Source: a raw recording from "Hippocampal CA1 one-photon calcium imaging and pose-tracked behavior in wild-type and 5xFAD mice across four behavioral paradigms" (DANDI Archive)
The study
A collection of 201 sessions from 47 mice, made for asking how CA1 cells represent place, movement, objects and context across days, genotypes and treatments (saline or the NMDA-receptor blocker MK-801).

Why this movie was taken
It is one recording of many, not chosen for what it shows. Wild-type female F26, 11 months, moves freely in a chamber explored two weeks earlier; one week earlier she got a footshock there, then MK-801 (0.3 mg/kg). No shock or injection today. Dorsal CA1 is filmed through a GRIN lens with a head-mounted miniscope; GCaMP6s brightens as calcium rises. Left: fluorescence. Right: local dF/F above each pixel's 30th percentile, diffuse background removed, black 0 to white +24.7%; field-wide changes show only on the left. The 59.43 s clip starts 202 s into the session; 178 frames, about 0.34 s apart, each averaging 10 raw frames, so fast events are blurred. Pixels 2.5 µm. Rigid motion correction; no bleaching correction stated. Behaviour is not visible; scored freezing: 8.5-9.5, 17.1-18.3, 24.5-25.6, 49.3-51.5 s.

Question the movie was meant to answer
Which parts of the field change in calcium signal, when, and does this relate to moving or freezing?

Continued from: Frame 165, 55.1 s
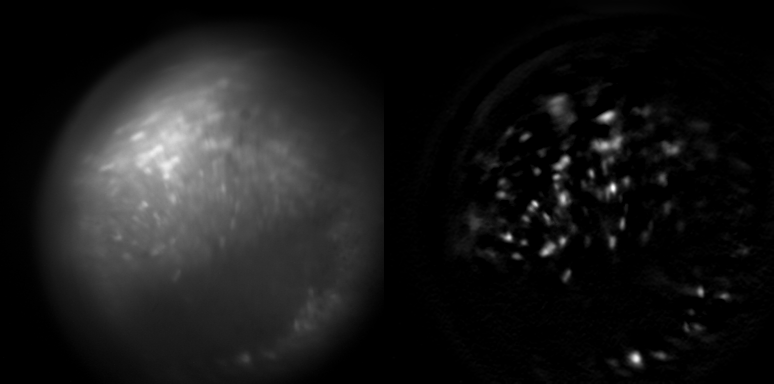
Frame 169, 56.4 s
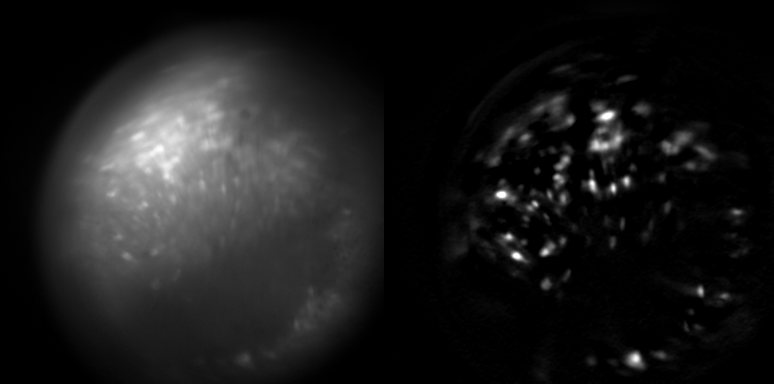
CA1 recruits several new cells well after the last scored freezing, so this fresh round of activity again needs no immobility. In a short row between the dense band and the dim zone, three somata take the lead in turn: the middle one peaks near 55.4 s and fades, one neighbour jumps by 55.7 s, and the other keeps climbing to 56.4 s. They probably share some input but fire separate bursts. Toward the side of the field, one soma brightens sharply by 55.7 s and another by 56.1 s. Both stay bright and show in raw fluorescence, while a nearby touching pair peaks and weakens.

The dense band's soft signal closes into a ring by 56.1-56.4 s. It is several somata wide, so overlapping cells and neuropil, perhaps around a vessel, are likelier than one cell. Curved streaks along the band's outer side appear together at 55.7 s, when raw texture also sharpens, so a focus shift probably contributes there. The brightest far-edge cell persists.

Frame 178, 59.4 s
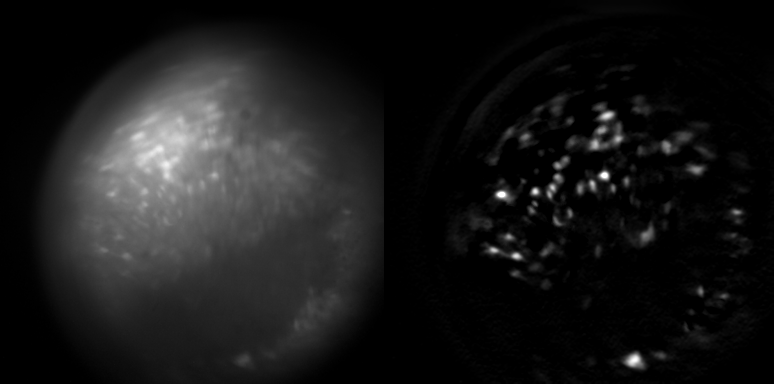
CA1 adds another strongly active cell to the row between the dense band and the dim zone, over five seconds after the last freezing bout. This soma, dark at 56.4 s, is bright by 57.1 s and leads the field's inner part through 59.4 s. It shows in raw fluorescence too, so repeated spiking is likely. Two row-mates brighten with it and then weaken, which again suggests shared input but separate firing.

A nearby chain of somata changes member by member: one long-lit member peaks at 57.1 s and fades, one at its end switches on by 57.1 s and brightens again from 58.4 s, and those between strengthen from 57.8-58.1 s. A curved signal grows beside it from 58.4 s, perhaps touching cells. At the dim zone's border, a soft wedge larger than one soma appears by 57.8 s and persists, probably an out-of-focus cell or group. Several cells toward the side fade as calcium clears. The dense-band ring now resolves into separate spots, supporting several cells.

Across the clip, cells switch on both in freezing and out of it. Onsets are somewhat more frequent during freezing than outside, but no more so than chance alignment allows, and they are not concentrated in the two seconds before a bout; four brief bouts cannot establish a link.

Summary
CA1 cells, mostly pyramidal though the CAG promoter also allows interneurons and some glia, work as a sparse, changing population: spike bursts bring in calcium, GCaMP6s brightens, then fades over a second or more as calcium clears. Of 231 spots that become bright at some time, about 4-15% are bright at once; of those bright at one moment, about a third still are 5 s later and a sixth 10 s later. The edge cluster bright at 0 s fades as a nearby soma climbs to a peak near 3.4 s and stays lit past 8 s. A local group switches on near 7.7-8.4 s, gains members during the first freezing bout and outlasts it. A row of somata joins almost together at 12.8-13.1 s, then winds down unevenly. A tight group at 29.2 s stays active past 34 s while slowly fading, probably through continued spiking, before the dense band brightens broadly at 37.9-38.9 s. Cells nearer the dim zone take over by 41-43 s. More join before and within the fourth bout (48-51.4 s), and a fresh round doubles the active area between about 54 and 56.4 s. Lens-rim changes coincide with pattern changes more than chance predicts, so slight focus shifts probably lie behind some weak signals.

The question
Partly answered. Where and when calcium changes is clear for the strongest cells: soma-sized spots across the dense band, the dim zone's border and the far edge, plus broader dense-band signal at 37.9-38.9 s. No link to behaviour could be shown. Cells switch on inside all four bouts (8, 8, 3 and 15 counted onsets), at 1.9 per frame against 1.3 outside freezing, but time-shifted comparisons give such a difference about a quarter of the time. Onsets are not concentrated in the 2 s before bouts, and similar ones occur far from freezing while she moves (13.1, 29.2-31.2 s). The onsets at 43.3 and 57.1 s also lie outside freezing, but body motion is low then, so they are not clean controls for stopping. Neither onsets nor active area follow the 2 s body-motion index in this clip. The same measure does find more activity with motion in a saline-treated wild-type mouse and, for active area, in this mouse's first exposure, so it can detect such a link; one clip per case cannot tie the difference to treatment. No field-wide switch is visible. Four short bouts, slow sensor decay, coarse motion values and unseen position prevent a firm conclusion.

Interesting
1. Neighbouring spots sometimes become active nearly together, as in the row at 12.8-13.1 s. Counted over the clip, near-simultaneous onsets exceed shuffled positions only for spots closer than 30 µm (21 pairs against about 9), and not at 30-120 µm. At that range light spread or one cell split in two could explain it, so locally shared input remains a guess, and the row may be a chance alignment. AAV-expressed GCaMP can also cause abnormal slow waves that recruit neighbours in CA1 (shown with another promoter, PMC11265795), which was not tested here. Two-photon imaging would separate these.

2. Some signals outlast a single burst's expected decay. Sustained firing at a falling rate is likely for the tight group from 29.2 s. A far-edge spot bright near 46 and 59.4 s is not sustained: it falls to about half by 51 s and rises again by 57 s, so it was probably active twice, though focus could contribute. Cell-type labelling and a calcium-independent reference channel would help.

3. Some striking onsets come shortly before scored freezing (7.7-8.4, 16.8, 23.2-23.8, 48.0-49.0 s), but counting all onsets shows no excess there, and body motion is still high during the third. Anticipation of stopping is therefore unsupported here. Aligning extracted events to frame-by-frame speed and position over the full session, against time-shifted controls, would test it properly.

